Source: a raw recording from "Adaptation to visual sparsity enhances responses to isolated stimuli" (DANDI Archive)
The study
The authors image genetically targeted neurons of the motion-vision pathways in the optic lobe of living, head-fixed Drosophila by two-photon microscopy while the fly views light and dark patterns. They ask how these neurons adapt to stimulus sparsity, that is, whether contrast changes are rare and isolated or dense. The optic lobe is built of repeating columns; neighbouring columns serve neighbouring points of the visual field.

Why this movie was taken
It is one of many recordings across cell types. It shows Mi1, ON-pathway (brightening) medulla cells, expressing GCaMP6f (brighter = more calcium; listed genotype +;UASGC6f;R19F01), in a female 2-7 days old. One plane; one minute from 6.7 min into a 15 min recording. Top: fluorescence, background-subtracted. Bottom: change from each pixel's median in this clip (grey none, white brighter, black dimmer). 195 frames, each averaging 4 raw frames, about 0.31 s apart at the stated 13 frames/s (the file also carries a conflicting rate of 3). Stimulus identity and times, and scale, are not recorded. Speckle is photon noise; paired black and white edges may be tissue motion; faint stripes may be stray stimulus light. The excerpt was not chosen for its content and may be uneventful.

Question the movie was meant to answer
Does calcium in Mi1 neurons change during visual stimulation, and if so, when, where and in which direction?

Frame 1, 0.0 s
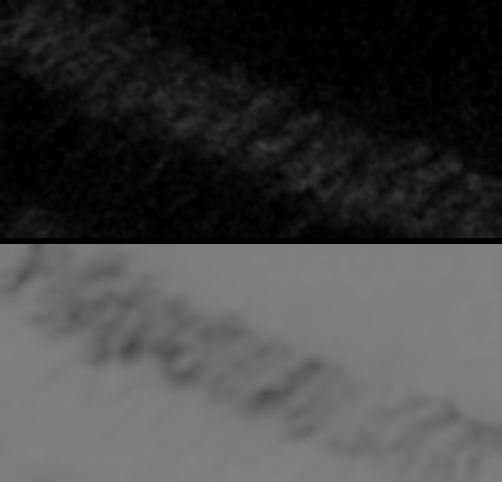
Mi1 neurons, one in each medulla column, are sitting at low calcium as the clip opens. From other work, light reduces glutamate release from the lamina cell L1 onto Mi1, and Mi1's ON response needs the glutamate-gated chloride channel GluClα in the visual system. Removing the channel from Mi1 alone spares the response, however, and GABA receptors also contribute, so the sign change from light to Mi1 excitation is spread over several synapses (PMC6845231). Mi1 then depolarises, calcium enters, and its cholinergic terminals in layer M10 excite the direction-selective T4 cells (PMC8891015). Mi1 arborises mainly in M1, M5 and M9/10.

Here the arbors of many neighbouring Mi1 cells merge into one oblique band, probably one of those layers, with streaks crossing it that are likely the repeating columns. Faint threads leave one side and are probably neurites connecting to another layer, perhaps the weak patch at the edge of the field. Position along the band therefore maps position in visual space, and the experiment can ask which columns respond, and how the response depends on whether contrast changes are sparse or dense.

GCaMP6f is dim throughout the band, and nearly every column lies below its own median for the minute, most strongly in the middle and toward one end. Bleaching would make the start brighter, not dimmer, and the lack of paired light edges argues against a simple shift. The cells are probably between ON responses or facing a dark pattern, but the stimulus is unrecorded.

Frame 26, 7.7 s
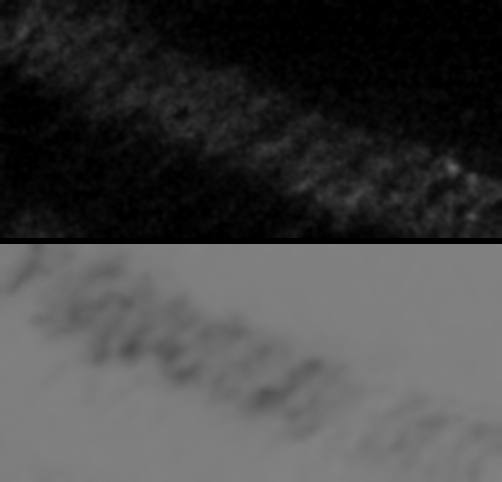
Mi1 columns have fired three brief calcium transients, each favouring a different group, and are settling back toward their opening level. From 2.8 s GCaMP6f rises along the whole band, and by 3.1 s the middle is almost twice as bright as at the start. At 3.4 s the columns toward the end that began nearest its own median, called the far block here, and the far tip beyond them go on to three to four times their opening level as the middle already fades. A smaller response at 4.6 s is strongest in the outer far block. The third, at 6.8-7.1 s, begins in columns on the middle's border with the far block, including one spot at the layer's edge. It then involves the inner far block and far tip, reaching about three times the opening level, while the outer far block between them rises only about twofold. By 7.7 s it has mostly faded.

Brightening in the parts of the visual field these columns serve probably relieved their inhibition, and the recovery within about a second suggests transient ON responses. The change of leader fits stimuli at different places on top of a weak shared drive. Spontaneous activity can't be excluded without stimulus times. Background stayed dark and no paired edges appeared, so stray light or tissue motion is unlikely.

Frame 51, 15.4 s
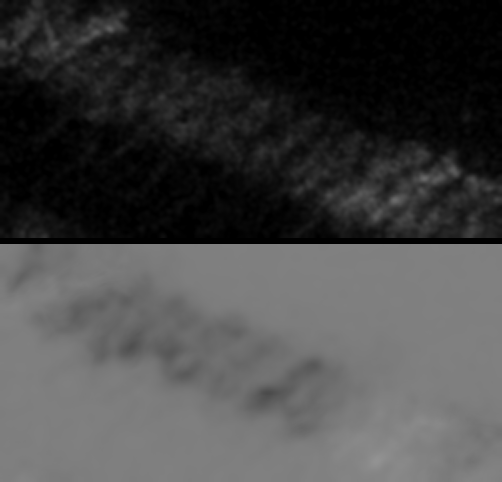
Mi1 columns are recovering from the strongest calcium transient so far, centred in the inner far block with a weaker focus at the outer edge of the near side, the opposite end of the band. Before it the band responded weakly together twice, at 8.9-9.2 s and 11.1 s, when most columns reached 1.5 to 2 times their opening level and fell back within a second. At 13.2 s the whole band rises again. The inner far block then keeps climbing for a second, to nearly five times its opening level at 14.2-14.5 s, and the near-side patch also rises well above its median. The middle only doubles and is almost back down by 14.8 s. At 15.4 s the far block is dimmer but still raised.

Neighbouring columns view neighbouring points, so two distant parts of the visual field probably brightened at about the same time, with little lasting drive to the region between. Antagonistic surround inhibition, reported for Mi1, could sharpen that contrast. The repeated small shared rises could reflect weak wide-field drive, and slight focus changes could add to them, but neither easily explains the strong local patches.

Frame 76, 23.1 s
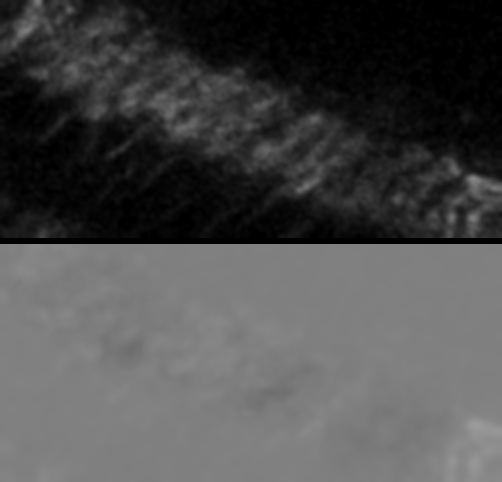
Mi1 columns have stopped returning to their low level: the band has stepped up and is holding there, with the far block raised least. First the far block fired again. GCaMP6f peaked there at 16.3-16.6 s in elongated streaks, probably single columns' arbors, with a weaker rise elsewhere, and this time the outer columns responded more strongly than at 14.2 s and the inner ones slightly less. By 17.8 s it had collapsed.

After a lull of about three seconds, columns at the far tip brightened by 20.6 s. By 21.8 s the middle and the near tip had joined, and their neurites brightened too. At 22.2-23.1 s the middle and near side hold at about three times their opening level, near their medians, and the far tip stays higher still, while the far block slips to about 1.7 times its opening level, slightly below its median.

Earlier transients halved within about 0.3 to 0.6 s, so a level held for over a second needs continuing calcium entry. Light probably moved to, or switched on in, a different part of the visual field, or contrast changes there became more frequent. A focus shift could add a shared rise, but would not easily explain this reversal between columns.

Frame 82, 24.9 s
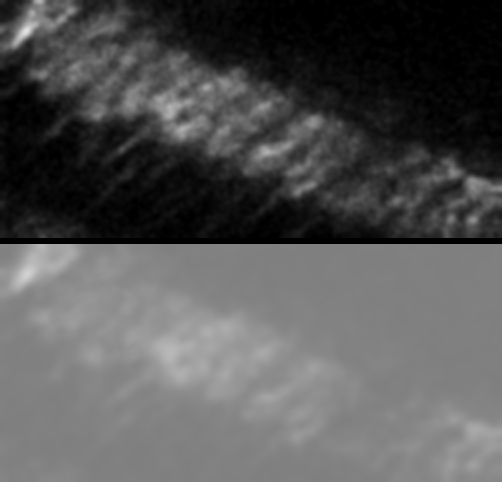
Mi1 columns in the middle of the band now step up again, well above their median, so the hold at 23.1 s was the first stage of a larger rise rather than the whole response. After a slight dip along the band at 23.7 s, GCaMP6f jumps almost everywhere within one frame, about 0.3 s, lifting the middle by about half. The response then becomes selective: by 24.6 s the middle columns have strengthened while columns on both sides fade slightly, and the near tip flares. By 24.9 s the neighbours on both sides have risen again and the middle is at about six times its opening level. The far block, which led earlier, falls back from its own brief rise and stays only modestly above its median.

This level already exceeds anything the middle reached in the earlier weak transients, when it no more than doubled or so. Fast onset with sustained, local growth suggests that brightening in the middle columns' visual field relieved their inhibition repeatedly, each response arriving before calcium had been cleared. Neurites below the middle brighten too, consistent with calcium rising outside the layer's arbors. A focus shift could contribute to the shared jump, but not easily to the middle strengthening as its neighbours fade.

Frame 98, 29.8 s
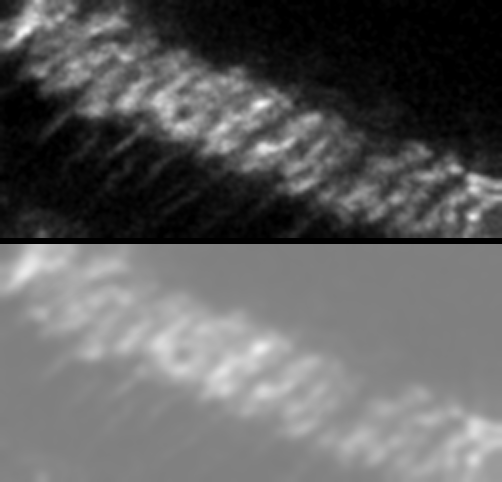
Mi1 columns along the whole band are firing together, the second widespread response of these five seconds and the longer one. The middle stays high to 26.2 s, joined by a flare in the border columns, then dips at 26.5 s only to about four times its opening level. At 26.8 s the whole band brightens within one frame, and the far block reaches nearly five times its opening level, but by 27.1 s it has lost most of the rise. At 27.4 s the middle fires again while the far block, this time, responds more weakly. GCaMP6f then falls over about a second to a low at 28.6 s, when the far block is below its median and the middle still close to four times its opening level. A small rebound at 28.9 s favours the middle, near side and border. From 29.2 s everything rises together and holds to 29.8 s, with the far block the last to peak.

The stimulus probably brightened a wide area of the visual field twice, so the complementary pattern I described at 23.1 s is not fixed. Because the middle never returns to its opening level, its calcium entry is probably being renewed several times in this interval. Fine arbor texture shifts between 26.8 and 28.6 s, so tissue motion may add to those swings, but the differing responses along the band suggest it isn't the sole cause.

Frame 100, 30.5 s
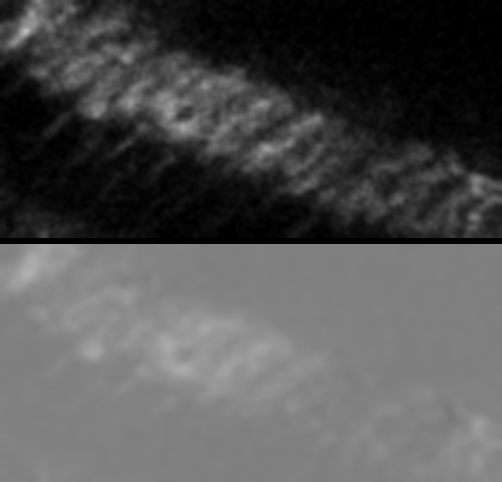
Mi1 columns along the whole band are now losing calcium together, but recovery is uneven and incomplete. GCaMP6f has dropped somewhat everywhere by 30.2 s, with its pattern largely intact. By 30.5 s the far block, the last to peak, has lost most of its rise and is near its median. The middle has lost only about a third of its brightness and remains about five times its opening level, with the near side, far tip and a spot at the layer's edge also raised.

The far block's fall, about half in 0.5 s, is close to the speed of recovery after the isolated transients earlier, so calcium entry probably stopped there while pumps and exchangers cleared the ions. The middle falls much more slowly than it did after those transients, so its excitation probably weakened rather than stopped. Either the light dimmed and inhibition partly returned, or Mi1's ON response decayed under steady light; without stimulus times these can't be separated.

The unlabelled gap changes shape slightly but stays distinct, so gross defocus is an unlikely cause of the drop.

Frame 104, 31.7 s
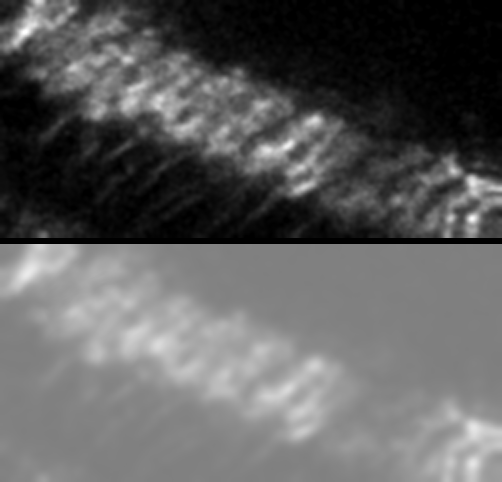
Mi1 columns along the band fire again, with the far block joining only weakly behind a sharp border. Through 31.1 s the far block's GCaMP6f slips to or just below its median, while the middle holds a plateau at more than five times its opening level. That steadiness fits continuing drive, since leftover calcium should keep falling.

At 31.4 s the columns on the middle's border with the far block start to rise. By 31.7 s they are among the brightest, at about eight times their opening level, with the middle and near side also strongly raised, and the far tip flares as much. The far block between them nearly doubles, but only to three or four times its opening level, so it stands out as a dim stretch between two bright ones.

The abrupt border fits one Mi1 per column: brightening probably excited neighbours on one side much more than those on the other. Border columns may respond strongly because the weakly driven side recruits less surround inhibition, though this is a guess. Crisper arbors and neurites suggest that steadier focus may contribute, but it wouldn't easily dim that one block.

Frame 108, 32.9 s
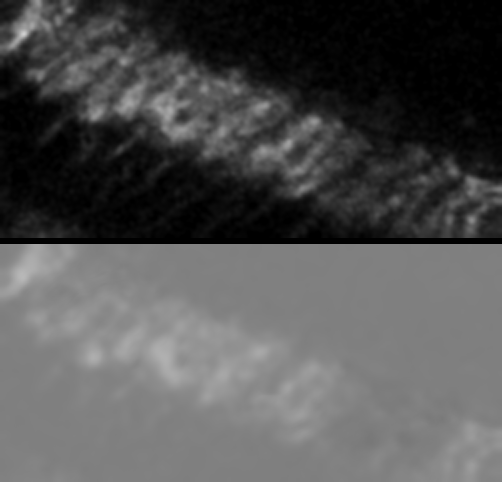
Mi1 columns held their calcium high for about a second, then lost a good part of it together within about 0.3 s. After a slight dip at 32.0 s, most clear in the near side and middle, GCaMP6f recovers by 32.3 s and stays raised through 32.6 s. By 32.9 s it has dropped along the band and in the neurites. The middle loses only about a third of its rise and is still more than five times its opening level, whereas the far block returns to about its median.

After the isolated transients earlier, GCaMP6f halved in a fraction of a second, so excitation probably continued or was renewed during that second and then weakened. The small dip could mark separate ON events or just a slight focus change.

The far block takes part in this response at a lower level, three to four times its opening brightness against seven to nine in the middle, and rises and falls with the rest. Its visual field was therefore probably driven less, rather than excluded. Border columns lose their lead and now only match the middle, so any surround advantage was temporary. Arbor shapes shift slightly at the drop, so motion may contribute, but the middle gap remains distinct.

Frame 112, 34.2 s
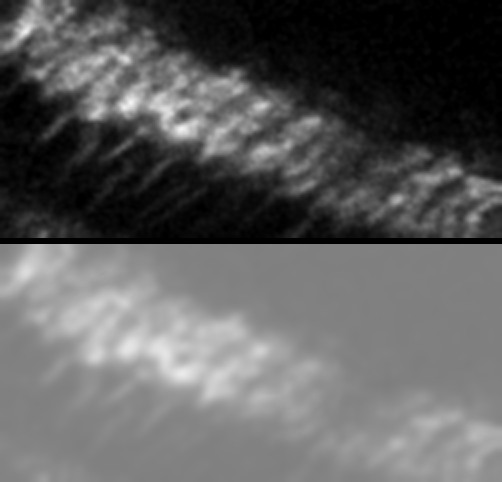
Mi1 columns in the middle and near side are firing again, this time joined by most of the far group, while a narrow stretch between them rises less. GCaMP6f recovers at 33.2 s, dips at 33.5 s, most in the middle and border, and partly recovers by 33.8 s, when the middle is about six times its opening level. It then jumps within one frame at 34.2 s. The near tip flares at 33.2-33.5 s, ahead of the others, falls by 33.8 s and rises again with them.

The high level between jumps again suggests continuing drive, with a new ON event probably relieving inhibition on top of it. The border columns, among the brightest at 31.7 s, fade to 33.8 s and now recover only modestly. The weakly driven region has therefore shifted toward the middle and no longer covers the whole far block, so it probably reflects the stimulus pattern rather than unresponsive cells.

Neurites brighten alongside the arbors, consistent with calcium rising along the cells. Paired edges near the border at 33.5 s indicate slight motion, but the middle gap stays distinct through the jump.

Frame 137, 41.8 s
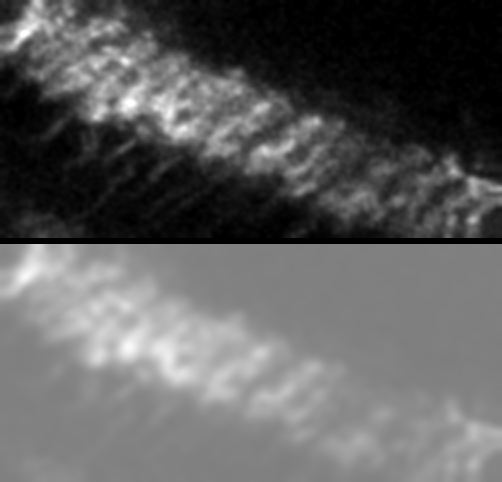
Mi1 columns in the middle and near side are now in a long, slowly climbing high-calcium state, while the far block swings between strong responses and near rest. From 34.2 to 41.8 s the middle's GCaMP6f never falls below about seven times its opening level, and by 41.5 s the middle and near side reach about ten times theirs. The far block falls close to its opening level at 35.4 and 36.9 s, rises about fivefold at 37.5 s, sags to about twice its opening level at 39.1 s and rises fivefold again at 41.5 s. Border columns dim at 36.6-36.9 s, then regain strong streaks at 37.2-37.5 s and keep them as the far block fades. The far block's peaks coincide with smaller peaks in the middle, so the groups share timing but differ in how far they fall between events.

GCaMP6f would have decayed well within these seven seconds, so the middle is probably being re-excited by frequent ON events, perhaps denser contrast changes there. Steady light alone is less likely, because Mi1 calcium decays from its peak to a plateau within about 2 s of maintained light (PMC6845231) rather than climbing. Arbor detail scaled with brightness stays much the same, so focus drift is unlikely to be the main cause of the climb.

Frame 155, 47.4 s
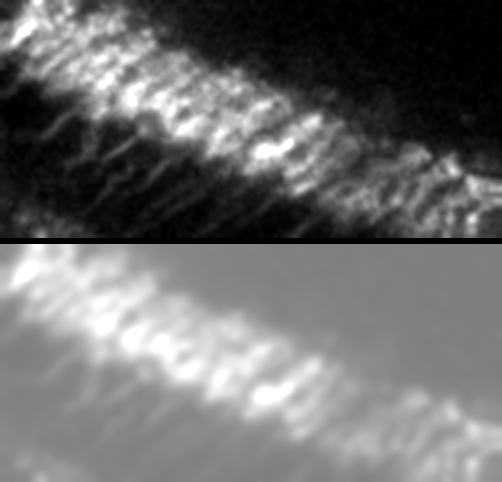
Mi1 columns in the middle and near side, climbing since about 22 s, now reach their highest calcium so far, about eleven to thirteen times their opening level, while the far block joins in at about five times its own. At 42.8 s GCaMP6f is high in the middle as the far block sags. After that the whole band moves together: it dims to 44.0 s, when the far block is almost at its opening level and the middle still about seven times above its own. It rises at 44.6 s, sags at 45.2 s, recovers by 45.8 s and dips again at 47.1 s. Within one frame, at 47.4 s, the middle then gains nearly half and the far block nearly doubles. Border columns brighten most sharply, ending in one intense streak.

Repeated ON events probably keep relieving inhibition across the band, with the middle driven hardest. The response builds rather than declines, so any adaptation that reduces it is not visible here.

The shared swings suggest a common input reaching all groups, with the far block recovering more fully between events. Neurites and the weak patch, probably another Mi1 layer, brighten too, as calcium spreading through whole cells would predict. Arbors and neurites look crisper as they brighten, but detail relative to brightness hardly changes, so focus drift is a minor contributor at most.

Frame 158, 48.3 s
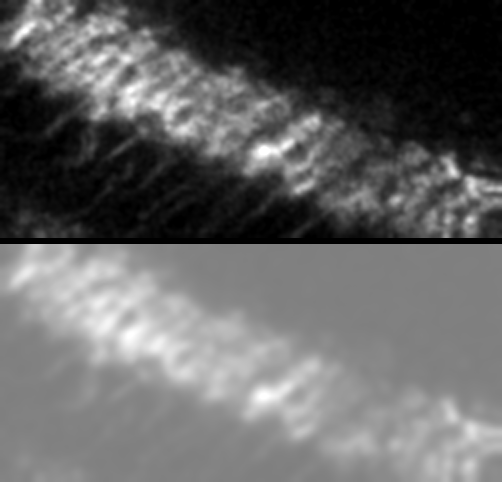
Mi1 columns in the middle and near side are now losing calcium after their peak, but the far block peaks slightly later and ends close to where it started. At 47.7 s GCaMP6f is still near peak across the middle and has risen further in the far block, to about seven times its opening level. It then falls along the whole band at 48.0 s. By 48.3 s the middle and near side have almost levelled off, still at nine or ten times their opening level, while the far block and border are still falling.

Excitation probably weakened rather than stopped, since the middle settles at a high level instead of continuing down. Either inhibition partly returned, or the latest ON response faded while other drive continued. The far block's peak comes one frame, about 0.3 s, after the middle's and is shared by the border and far tip, so the band-wide swings I described at 47.4 s are not fully synchronous and that side of the visual field may have brightened slightly later.

The border streak dims least, perhaps because its column had the most calcium to clear or is still driven. Neurites and the weak patch dim too, but the arbors stay crisp, so defocus is an unlikely cause.

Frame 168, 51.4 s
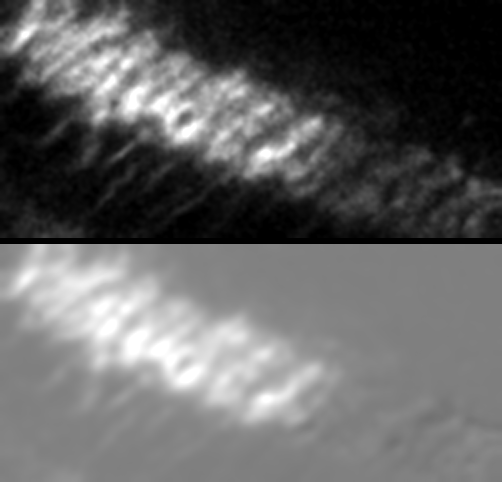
Mi1 columns have split at a sharp border: the middle and near side are at one of their strongest levels, while the far block has lost nearly all of its raised calcium. Before this the band moved largely together. GCaMP6f recovers slightly by 48.6-48.9 s, drops along the whole band by 49.8 s, with most of the far block near median, and rises everywhere by 50.5 s. The far block climbs further to 50.8 s. At 51.1 s the whole band falls, and at 51.4 s the groups part: the far block continues down to about its median, taking the far tip with it, while the rest rebounds, most of all the columns between the middle and the border streak.

Probably the far block's visual field darkened, or stopped brightening, so inhibition returned there while the rest received another ON event. Losing active neighbours could also relieve surround inhibition, though that is a guess.

The border lies close to the one at 31.7 s, so a stimulus edge may recur there, but this time the groups move in opposite directions rather than by different amounts. Arbors shift slightly and the middle gap sharpens, but motion or focus would not easily produce opposite changes across one border.

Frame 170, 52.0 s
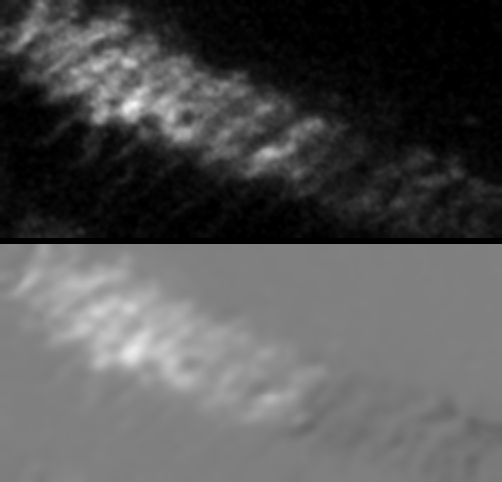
Mi1 columns in the middle and near side are now losing calcium too, roughly two-thirds of a second to a second behind the far block. GCaMP6f falls in two steps, at 51.7 and 52.0 s, but stays above median there, while the far block is already back close to its opening level. Border columns and those between them and the middle gap lose the most. The near half of the middle keeps more, especially one spot at the layer's edge.

Probably excitation weakened or stopped in the far block's visual field first and then in the rest, as a dark region spreading across it might do. The near tip also dims substantially, ahead of the middle, so a simple sweep is only a guess. At 48.3 s the far block peaked later than the middle; here it leads the fall, so the delay probably follows the stimulus rather than slower cells.

Neurites lose about half their signal, consistent with calcium falling along them. Slight focus change may contribute, though the gap stays distinct.

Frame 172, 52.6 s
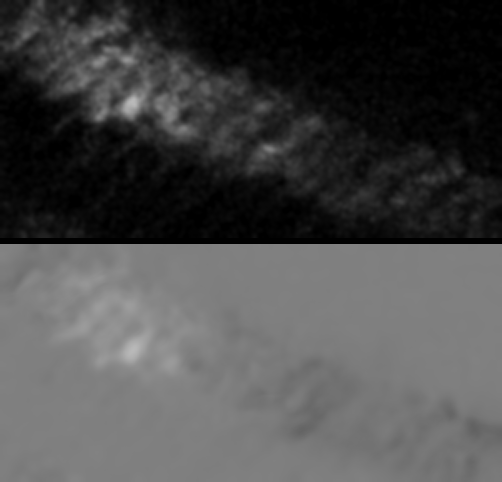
Mi1 columns are still losing calcium, and the loss is uneven: the border columns and those between them and the middle gap drop first and furthest, while the near half of the middle lags. By 52.3 s GCaMP6f has fallen to about median between gap and border, and part of the border is already below it. By 52.6 s the border is clearly below median and its neighbours slightly so, ending the high state this side had held, with dips, since about 24 s. The far block is at its opening level.

Following the far block's earlier fall, this order strengthens the idea of a dark region, or an end to ON events, spreading across the visual field and restoring inhibition. However, the extreme near tip also fell early and is now at or below median, so a one-way sweep is still a guess. The middle took about 0.7 s to lose half its rise, against about 0.3 s after the isolated transients at 9.2 and 16.3 s, so its drive probably tapered off instead of stopping at once.

The spot at the layer's edge remains brightest but is fading, so it probably has residual calcium or weak drive. The tissue shifts slightly here, so motion may contribute, but would not easily produce this order.

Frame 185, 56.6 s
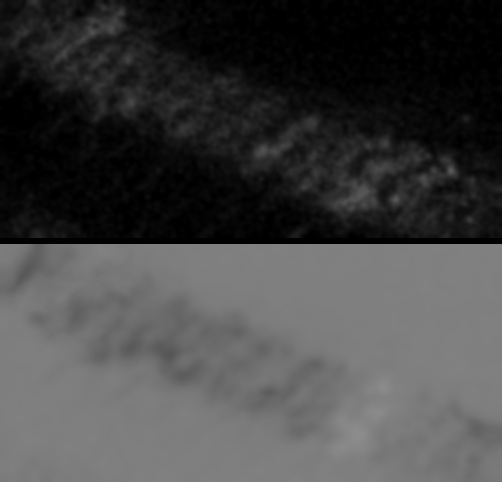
Mi1 columns have changed from a sustained state back to brief transients, and the last of these is strongest in far-block columns just beyond the border. Border columns rise briefly at 53.2 s as the near side fades, and by 53.8 s most of the band is at or below median. At 54.8 s GCaMP6f is up along the whole band, to roughly two to four and a half times its opening level, most in the near side and border, but is down by 55.4 s. A second shared rise comes at 55.7 s. At 56.0 s it is fading elsewhere as the far-block patch brightens, to about three times its opening level, and at 56.6 s that patch is still about double while the middle is nearly at rest.

ON events probably became briefer and more separate, with one favouring the far block's visual field as inhibition returned elsewhere. The middle's place below its median need not mean it is below rest, since its long high state raised its median. The border's quick recovery weakens the one-way dark sweep I suggested at 52.6 s.

Sharper neurites at 54.8 s suggest that focus contributed to that rise, but it would not easily explain the selective far-block response.

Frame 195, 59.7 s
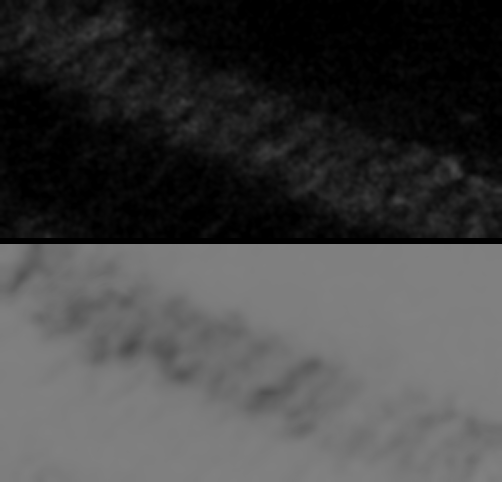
The Mi1 columns end the minute quiet again, after two more brief responses shared along the band. By 57.2 s GCaMP6f is two to three and a half times its opening level in most columns, highest in the border and inner far block, and a patch at the near side's outer edge flares. The far block stands clearly above its median and the middle only approaches its own, mainly because the middle's long high state raised that median. The band dips at 57.5 s, and a second, smaller rise follows at 57.8 s in the far block, border and far tip. The signal then fades through 58.8 s, and by 59.7 s nearly every column is at or below median and within about 40% of its opening level.

ON events probably became weaker and stopped, letting inhibition return everywhere. The low state resembles the opening, so the long high period was reversible. Arbors look softer at the end, so focus may add to the dimming. Overall, Mi1 calcium rises and falls repeatedly in column-specific patterns, but without stimulus times, linking them to visual events or adaptation remains inference.

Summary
Mi1 neurons, one per medulla column, carry brightening signals to T4. From other work, light reduces L1's glutamate release and, with GABAergic inhibition also involved, Mi1 is excited and calcium enters (PMC6845231).

In this movie, neighbouring Mi1 arbors form one band with three phases. Until about 20 s, columns start low and fire brief transients, each returning close to rest. Some are weak and shared along the band (9.2, 11.1 s) and others are local, strongest in the far block at 14.2 s (nearly five times its opening level). From about 21 s calcium stops falling back and climbs in steps: the middle is at three times its opening level at 22-23 s, six at 24.9 s and about eleven at 47.4 s. The far block responds in separate bursts of up to about seven times, falling close to rest between some of them. Frequent ON events probably keep renewing calcium entry. At 51.1-51.4 s the far block collapses, and the border, middle and near side follow in that order over about a second. From 53 s the band again gives only brief transients, and it is quiet by 59.7 s.

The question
Partly answered. Mi1 calcium clearly changes, and upward: brief rises of about two- to fivefold early and late, and a sustained rise of about tenfold for 30 s between them. Activity is widespread at 26.8 and 29.8 s and uneven at 14.2 s (far block and near edge favoured), 31.7 s (far block weak), 51.4 s (far block falling as the rest rises) and 56.0-56.6 s (far block favoured). Values below median at 0.0 and 59.7 s do not show inhibition below rest, because the long active period raised the median. Differences between columns and a dark background make motion or stray light unlikely as the sole cause. In another fly's Mi1 recording of this dataset, isolated band-wide transients about 6 s apart likewise give way to sustained high calcium, so the two modes probably reflect stimulus periods, perhaps sparse and dense. Without stimulus times, the movie cannot show that visual events caused these changes, whether brightening drove them, or whether Mi1 adapted to sparsity.

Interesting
1. The far block separates from its neighbours at a similar border at 31.7 s (weaker rise) and 51.4 s (opposite change), although the groups' rapid swings are mostly shared. A recurring stimulus edge, possibly sharpened by surround inhibition, could explain this. The separation is clear, its cause uncertain. Mapping receptive fields, then varying surround size or reducing inhibitory input to Mi1, would test it.

2. The middle and near side stay high from about 22 to 52 s and climb rather than adapt. Steady light alone fits poorly, since Mi1 calcium sags to a plateau within about 2 s of maintained light (PMC6845231). Dense ON events or a change in the fly's behavioural state could sustain it. Focus drift is an unlikely main cause, because arbor detail relative to brightness stays nearly constant as brightness grows. I am confident of the climb, less so of its source. Logged sparse and dense stimuli, tracked behaviour and a calcium-insensitive red marker would separate these.

3. Neurites and the weak patch, probably another Mi1 layer, follow the band through its rise and fall (34.2, 47.4, 52.0 s). Calcium may rise throughout each cell, with moderate confidence because focus also changes neurite visibility. Sparse labelling with simultaneous imaging of M1, M5 and M9/10 would show whether the layers respond alike.

